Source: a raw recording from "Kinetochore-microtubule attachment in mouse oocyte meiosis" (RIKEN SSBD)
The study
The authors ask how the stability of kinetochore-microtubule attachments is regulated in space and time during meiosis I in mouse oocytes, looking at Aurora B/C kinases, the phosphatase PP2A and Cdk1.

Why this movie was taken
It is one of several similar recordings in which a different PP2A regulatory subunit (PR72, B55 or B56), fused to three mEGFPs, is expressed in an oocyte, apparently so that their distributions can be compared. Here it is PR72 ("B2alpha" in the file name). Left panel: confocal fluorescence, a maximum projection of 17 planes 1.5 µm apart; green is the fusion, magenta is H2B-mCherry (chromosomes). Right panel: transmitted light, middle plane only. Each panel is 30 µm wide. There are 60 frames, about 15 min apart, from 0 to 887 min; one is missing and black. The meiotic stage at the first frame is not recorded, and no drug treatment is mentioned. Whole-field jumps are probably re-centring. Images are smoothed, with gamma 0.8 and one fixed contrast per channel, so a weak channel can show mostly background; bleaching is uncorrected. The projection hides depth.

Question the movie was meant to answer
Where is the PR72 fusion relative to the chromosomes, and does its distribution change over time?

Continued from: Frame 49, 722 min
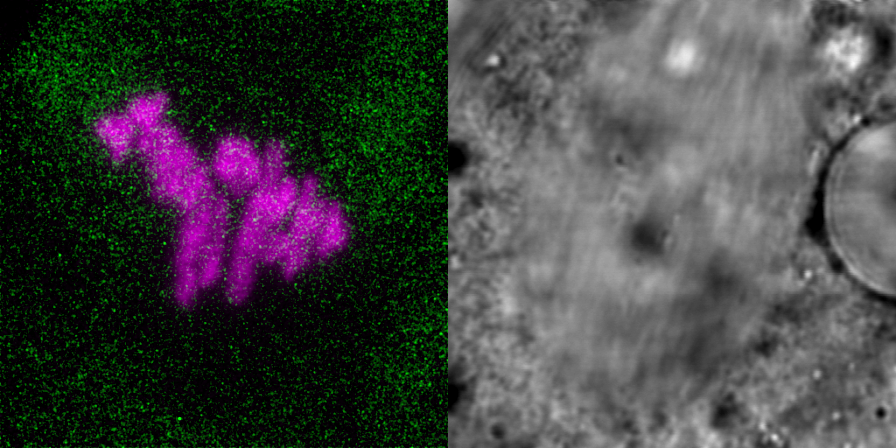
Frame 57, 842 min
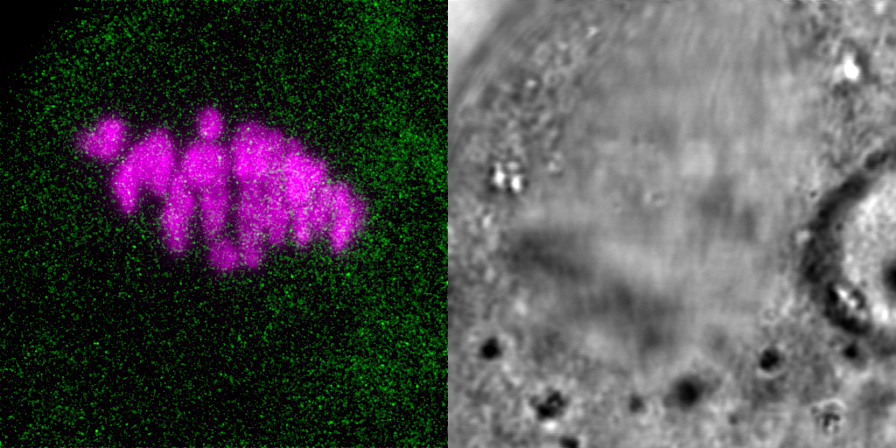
The oocyte is still stuck before anaphase nearly 14 h after nuclear breakdown, with its bivalents held near the spindle equator but not stably aligned. The long bivalents reaching toward one pole at 722 min had drawn back by 737 min, and the plate stays about 19-20 µm long and about 6-8 µm thick through most of its length, with fingers taking its full span along the fibres to 10-12 µm.

H2B-mCherry shows a small body beyond the plate toward one pole at 767 min and another toward the opposite pole at 782 min, neither distinct at 797 min. A small body protrudes again on the first side at 812-842 min. Probably unbalanced pulling and repeated attachment correction move these bodies; they could be separated homologs, small bivalents or stretched bivalent ends. The excursions are isolated and do not last, so this is not anaphase, and an active checkpoint remains plausible.

The vacuole's interior has looked textured again since about 752 min, as it did before 661 min, so this is probably a focus change. PR72 stays dim in the spindle region, without paired spots even on the isolated bodies, so prolonged misalignment brings no visible kinetochore recruitment.

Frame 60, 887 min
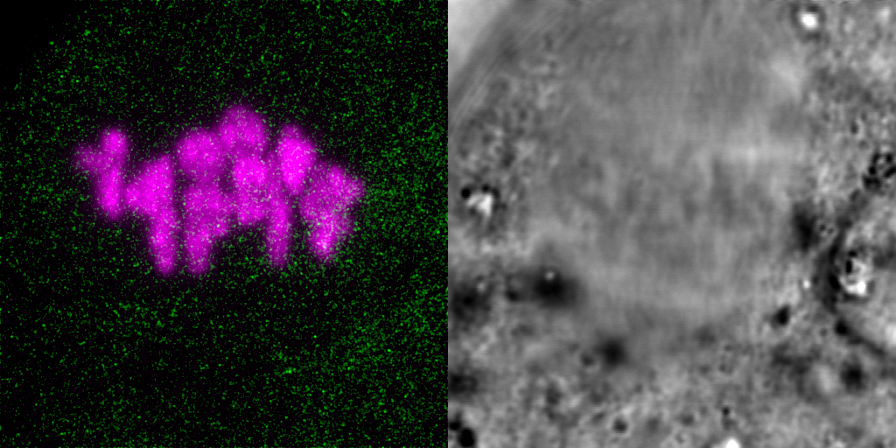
The oocyte ends the recording without visible anaphase, about 14.3 h after nuclear breakdown, its bivalents still being pulled about the spindle equator. The small body protruding toward one pole at 842 min is no longer distinct by 872 min, another short-lived excursion. By 887 min, three or four long bivalents or overlapping pairs reach toward the opposite pole, along the fibres, and the array spans about 11 µm along that axis. A rounded body at the plate's end is replaced by an elongated one parallel to the fibres, either by turning or by overlapping a neighbour. Unbalanced tension on linked homologs would explain this. Some gaps lie across the fibres, but central bodies interrupt them, so there are no two separating groups. The nearest chromatin lies about 6-7 µm from the oocyte surface, against about 9 µm at 541 min, so the spindle has stayed near the cortex without dividing.

PR72 stays low in the spindle and stronger in nearby cytoplasm, without paired spots. Across the movie, its clear changes are entry at nuclear breakdown, depletion from the spindle region, and concentration in a perispindle shell from about 105-150 min until the spindle lengthened through it at 526-556 min. Visible chromosome targeting never appears, although weak kinetochore binding could be lost in the noise.

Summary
The oocyte left prophase arrest between 15 and 30 min. Its nuclear envelope and nucleolus broke down, probably under rising Cdk1, and the PR72 fusion entered the former nucleus as chromatin condensed. By 75 min bivalents had moved outward around a PR72-poor zone, probably a growing microtubule mass, and by 150 min they formed a wide ring. The array then contracted to about 17 µm by 301 min, while individual bivalents were still being repositioned, as expected during attachment correction. Several inner bivalents became roughly parallel by 406 min, then turned quickly after 481 min. Spindle fibres appeared at 511-526 min beside long, stretched bodies, consistent with homologs pulled toward opposite poles, and from 541 min the oocyte surface was in view, so the spindle probably lay nearer the cortex. A ragged edge-on plate formed by 601 min but was not held: from 631 min small bodies repeatedly left it toward either pole and returned. No two separating groups appeared by 887 min, so this oocyte showed no visible anaphase I about 14.3 h after nuclear breakdown. Attachments and tension were inferred, because kinetochores and microtubules were unlabelled.

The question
PR72 was cytoplasmic and largely kept out of the nucleus at 0 min. It rose to about three quarters of the cytoplasmic level over the chromatin by 30 min, then fell to about 0.6 of the brightest cytoplasm among the bivalents by 150 min and about half by 256-301 min. Over the same period it became concentrated in a shell 4-8 µm outside the bivalents, growing from about 105 min and lost at 526-556 min as the spindle lengthened. Isolated bivalents carried no paired kinetochore-like spots at any time, whereas in one of two B56 recordings from the dataset the fusion is enriched around the bivalents as a diffuse cloud with small bright spots. The movie therefore answers partly: PR72 is perispindle and cytoplasmic, not visibly chromosomal, but weak kinetochore binding could be lost in noise, projection and dimming signal. The depletion is not a fixed property either, since another PR72 oocyte in the dataset kept the fusion even across its spindle region. The movie never tests anaphase.

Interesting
First, alignment was not held and anaphase never appeared. Control mouse oocytes in one study took about 8 h from nuclear breakdown to polar body extrusion (PMC6416240), so delay is fairly certain. Excess PR72 alone is unlikely to block division outright: two other PR72 oocytes appeared to enter anaphase about 8 h after breakdown, while a third still held a plate at about 13 h. An active checkpoint, a higher dose or stress remain possible. The vacuole is weak evidence of late stress, because similar spheres sat near the nucleus of the other PR72 oocytes from the start. Compare uninjected, mEGFP-only and low-dose oocytes, image securin, and add an Mps1 inhibitor.

Second, PR72 built a shell in fine-grained cytoplasm around the spindle and was dim farther out, beside large granules. In other work, an ER vesicle layer surrounded by mitochondria encloses the oocyte spindle (PMC6959240). PR72 might associate with those organelles, or simply fill accessible volume; I am unsure. Co-image free mEGFP of another colour with mitochondrial and ER markers, in single planes.

Third, two small lobes moved together while their spacing varied between about 1.8 and 2.7 µm from 256 to 466 min, before I lost track of them. Linked homologs under fluctuating tension are likely, but tilt or two small chromosomes remain possible. Track labelled kinetochores in 3D at shorter intervals, with and without Aurora B/C inhibition.

